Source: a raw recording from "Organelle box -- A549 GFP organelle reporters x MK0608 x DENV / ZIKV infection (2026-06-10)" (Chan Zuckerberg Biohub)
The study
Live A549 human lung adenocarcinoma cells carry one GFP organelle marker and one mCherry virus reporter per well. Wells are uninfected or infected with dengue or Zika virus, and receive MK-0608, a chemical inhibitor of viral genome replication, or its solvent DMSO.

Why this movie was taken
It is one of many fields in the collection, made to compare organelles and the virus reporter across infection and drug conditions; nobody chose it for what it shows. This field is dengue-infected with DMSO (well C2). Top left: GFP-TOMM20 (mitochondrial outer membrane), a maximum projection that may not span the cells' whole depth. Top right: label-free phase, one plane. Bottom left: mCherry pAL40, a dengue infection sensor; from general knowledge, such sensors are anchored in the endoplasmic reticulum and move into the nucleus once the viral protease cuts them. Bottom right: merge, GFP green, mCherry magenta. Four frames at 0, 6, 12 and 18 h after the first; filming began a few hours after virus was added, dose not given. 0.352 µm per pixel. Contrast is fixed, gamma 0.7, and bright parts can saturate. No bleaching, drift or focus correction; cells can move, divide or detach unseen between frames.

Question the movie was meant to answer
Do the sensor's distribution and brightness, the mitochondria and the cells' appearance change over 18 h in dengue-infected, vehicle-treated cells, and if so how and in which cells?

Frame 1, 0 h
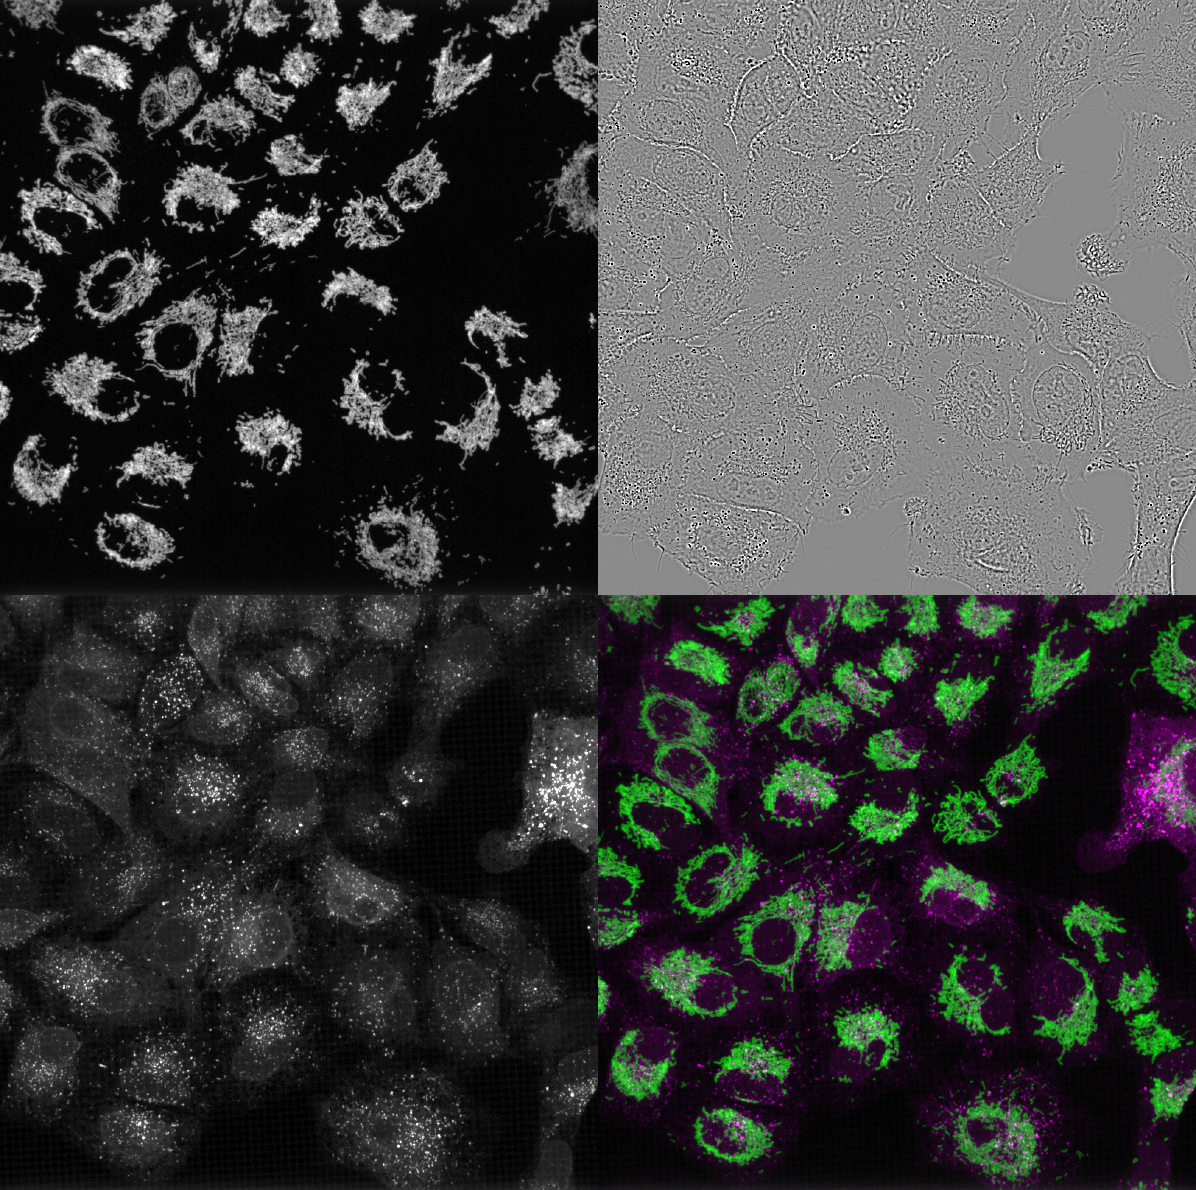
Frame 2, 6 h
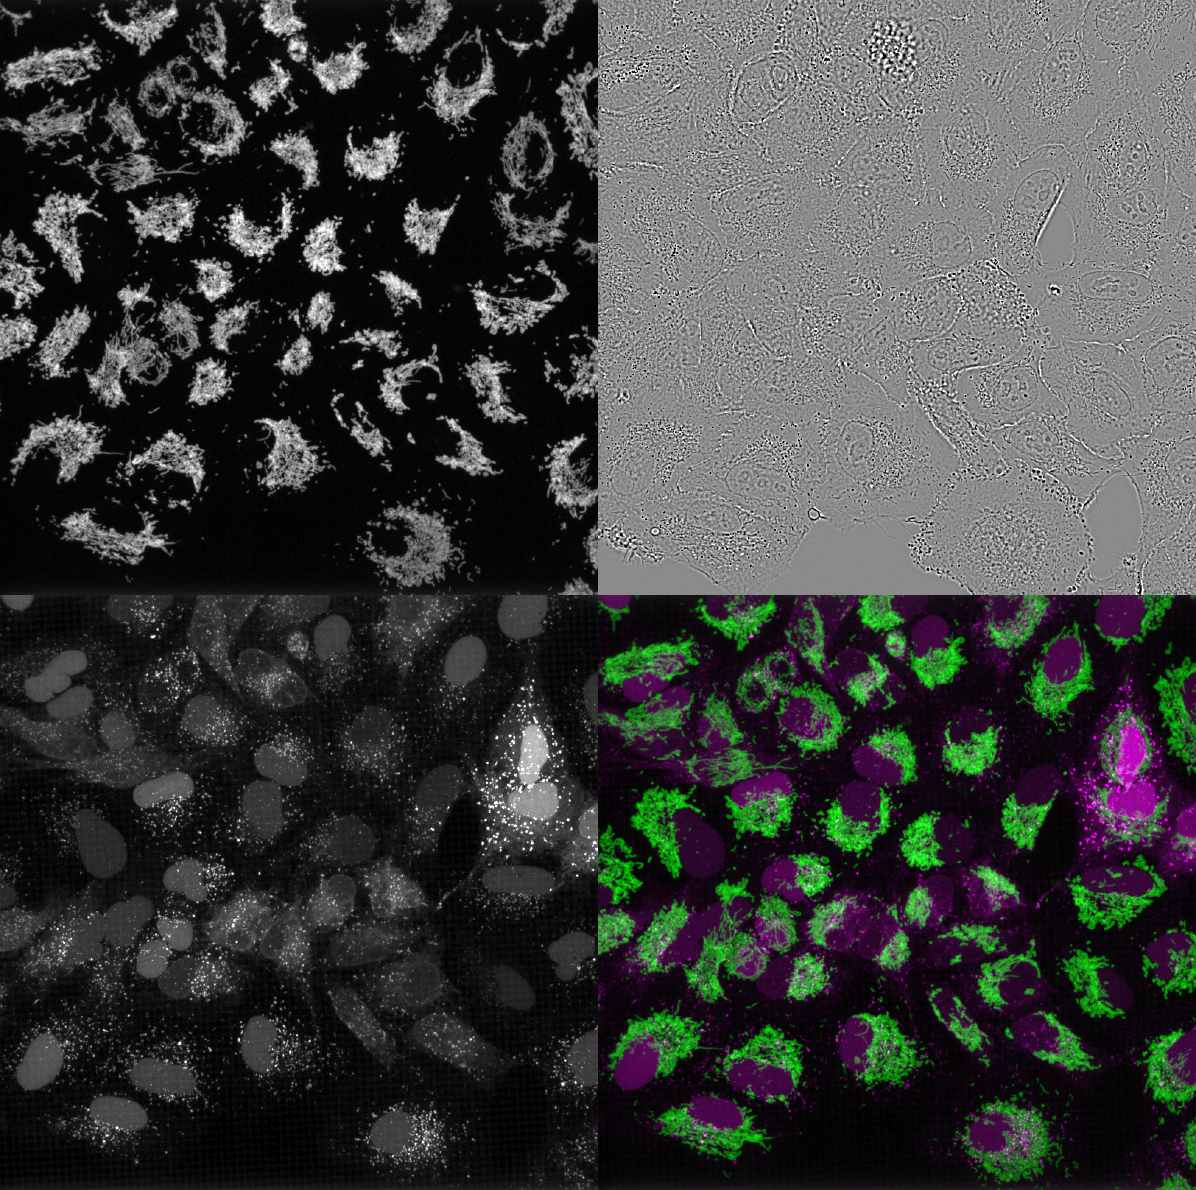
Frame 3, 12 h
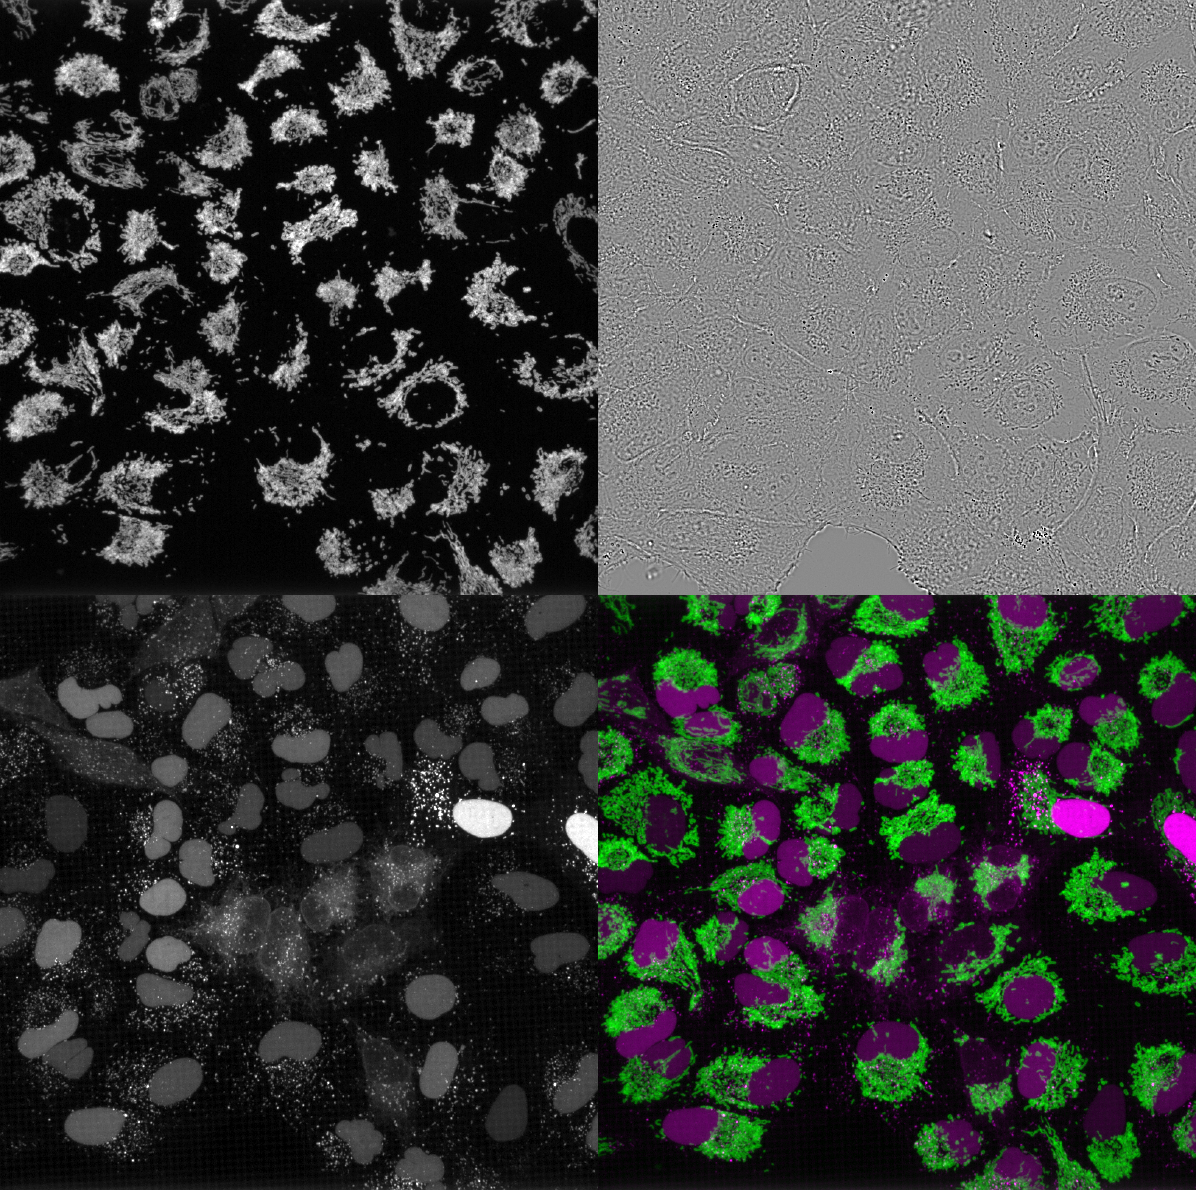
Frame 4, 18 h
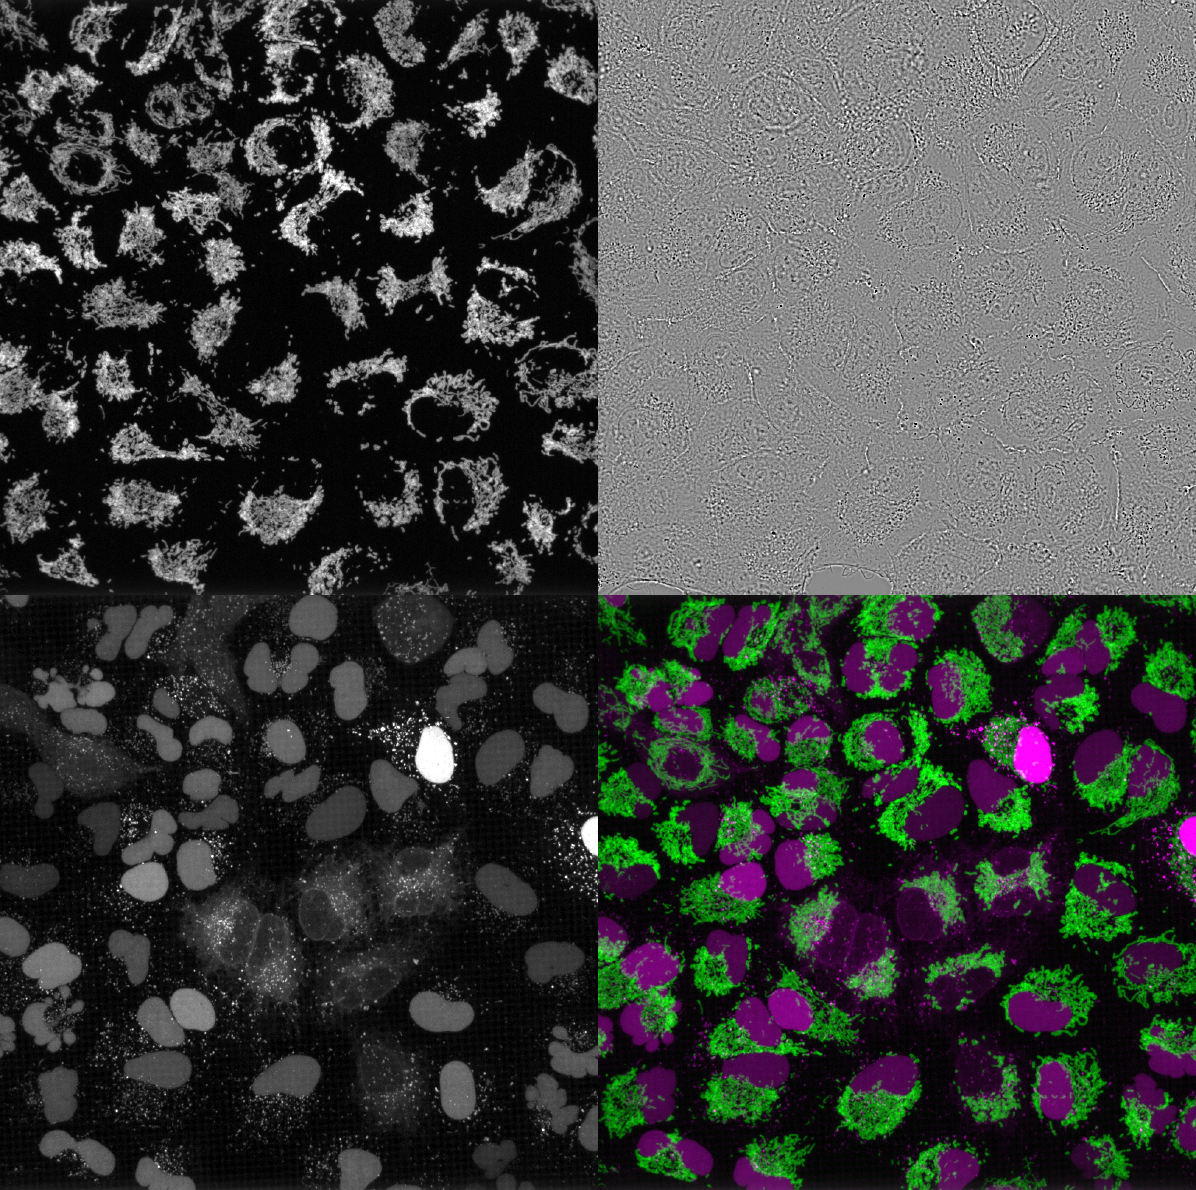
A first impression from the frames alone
A patch of cells stays unconverted for 12 h beside converted neighbours. Frames: at 6, 12 and 18 h a connected group keeps ER-like cytoplasmic haze with outlined nuclei no brighter than the cytoplasm. Most surrounding cells have filled nuclei by 12 h, and the patch does not visibly shrink between 12 and 18 h. Knowledge: random escape from infection should scatter holdouts, and new virus from neighbours could convert them later. Inference: shared ancestry (a clone with low entry or a poorly cleavable sensor) or local interferon protection could make the holdouts contiguous. Individual cells are not tracked through the 6 h gaps, and one patch could arise by chance.

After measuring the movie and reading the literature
Sensor-negative cell island may be two families
In a dish where dengue had switched on an infection sensor in most cells, one island of five touching cells stayed switched off for at least 12 hours, and four of them look like the daughters of two neighbouring cells, so shared ancestry, though not proven, may be part of why the holdouts sit together.

First, what is missing: no division was seen, no viral RNA or protein was stained, and every dengue-DMSO field comes from one well. The ancestry reading is therefore inference from four frames.

What is seen. The sensor sits on the endoplasmic reticulum and should fill the nucleus once dengue protease cuts it. By 18 h about 52 of 62 cells have done so. Five touching cells in the centre have not: they keep a hazy cytoplasm and a dark, outlined nucleus (nucleus/cytoplasm 0.36-0.69, including a sixth nearby), while ten converted neighbours have nuclei 2.7-29 times their surroundings. The same five are there at 12 h; at 6 h the group was wider and probably lost two cells to conversion. Their sensor looks as in the uninfected field.

Could processing make it? The movie does not state how the mCherry planes were combined, and reduction, gamma and a faint grid change levels. They act on the whole field, while converted and unconverted cells lie side by side, so they cannot switch five nuclei. A nucleus missed by a limited depth would not show the rim that is seen. Six-hour sampling does limit the family reading.

Why together? P and Q stand at 0 h where four of the five later stand, with sensor haze second and third of 26 points. At 6 h four small compact cells with small nuclei stand there at the same haze, which they keep to 18 h; the fifth and sixth are dimmer, like their likely mothers R and S. Two divisions would explain this simply. But two families then sit side by side, so the island is not one clone and sisterhood alone does not explain all of it.

Statistics cut both ways. Holdouts touch more than chance (p 0.005-0.042; 0.001 or below for the six central cells). Merging presumed sisters mostly removes this (p 0.09-0.64; 0.042-0.30 for the central cells), but the merged test finds only 31 of 60 simulated patches. So it neither proves kinship nor rules out local protection. Labels were by eye and the patch was picked after looking. One of three other fields has a looser group; two do not.

Interferon, an uncleavable sensor, crowding and chance all remain. The record reports nothing of this. Inherited infection differences are known in A549 clones with adenovirus (PMC11542551); a related dengue sensor paper gives conversion kinetics (PMC9640912). This is a real but small observation, a new case of a known kind. Deciding test: 10-15 min filming from inoculation to follow sisters, then NS3, dsRNA and interferon-protein staining over all fields and several wells.

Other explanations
1. Chance, about 22%. For: one reader-picked field, two of three other fields lack a patch, merged-sister p mostly above 0.05. Against: unmerged p about 0.001-0.04, but these treat sisters as independent.
2. Local protection (interferon or other secreted factor), about 15%. For: two sensor-level families fail side by side; the merged test could miss a local effect (power 31/60); A549 mount interferon responses to dengue (abstracts). Against: converted cells abut the patch and others converted within it between 6 and 12 h. No readout.
3. Sensor uncleavable in these cells although infected, about 10%. Against: two sensor levels fail together. The brightest sensor cell at the right edge converted by 6 h, so a high level alone is no barrier. Not testable here.
4. Local crowding, or late infection below detection, about 8%. Against: other crowded cells at upper left converted. Density was not measured.
5. Focus, display or projection artefact, under 1%: see full report.

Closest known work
Nearest opened: PMC11542551 (passages): Luria-Delbruck test in A549 with a GFP adenovirus; clonal isolates differ in infection more than technical noise (mean CV 0.259 v 0.115), kept at least 9 weeks. Same: cell line, inherited susceptibility. Differs: adenovirus, separate wells, no patches, no live sisters.
PMC9640912 (opened, passages): ER-anchored NLS dengue sensor, 20-min imaging in U2OS; translocation from about 8 h, half-maximum about 14 h. Same sensor principle; passages read report no holdout clusters.
PMC5826272 (abstract only): extreme cell-to-cell heterogeneity in dengue RNA; no space or lineage in the abstract.
PMC6039982 (abstract only): A549 pedigree correlations under a toxin; not virus.
PMC9682998, PMC7935137 (abstracts only): interferon protection of bystander A549; model of paracrine 'ring vaccination'.
Left as new: only the sight of a contiguous sensor-negative island with family-like sensor levels during dengue infection.

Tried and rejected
Automatic nucleus segmentation merges touching nuclei and fills hazy cytoplasm; used only to help hand labelling. GFP-TOMM20 as a mark of holdouts: mean 0.107-0.159 against 0.063-0.21 in converted cells, no separation. High sensor level as a barrier: rejected. 'Kinship is enough to account for the clustering': withdrawn after the power check. Frame registration of the mitochondria panel is unreliable at these correlations and was not used to track.

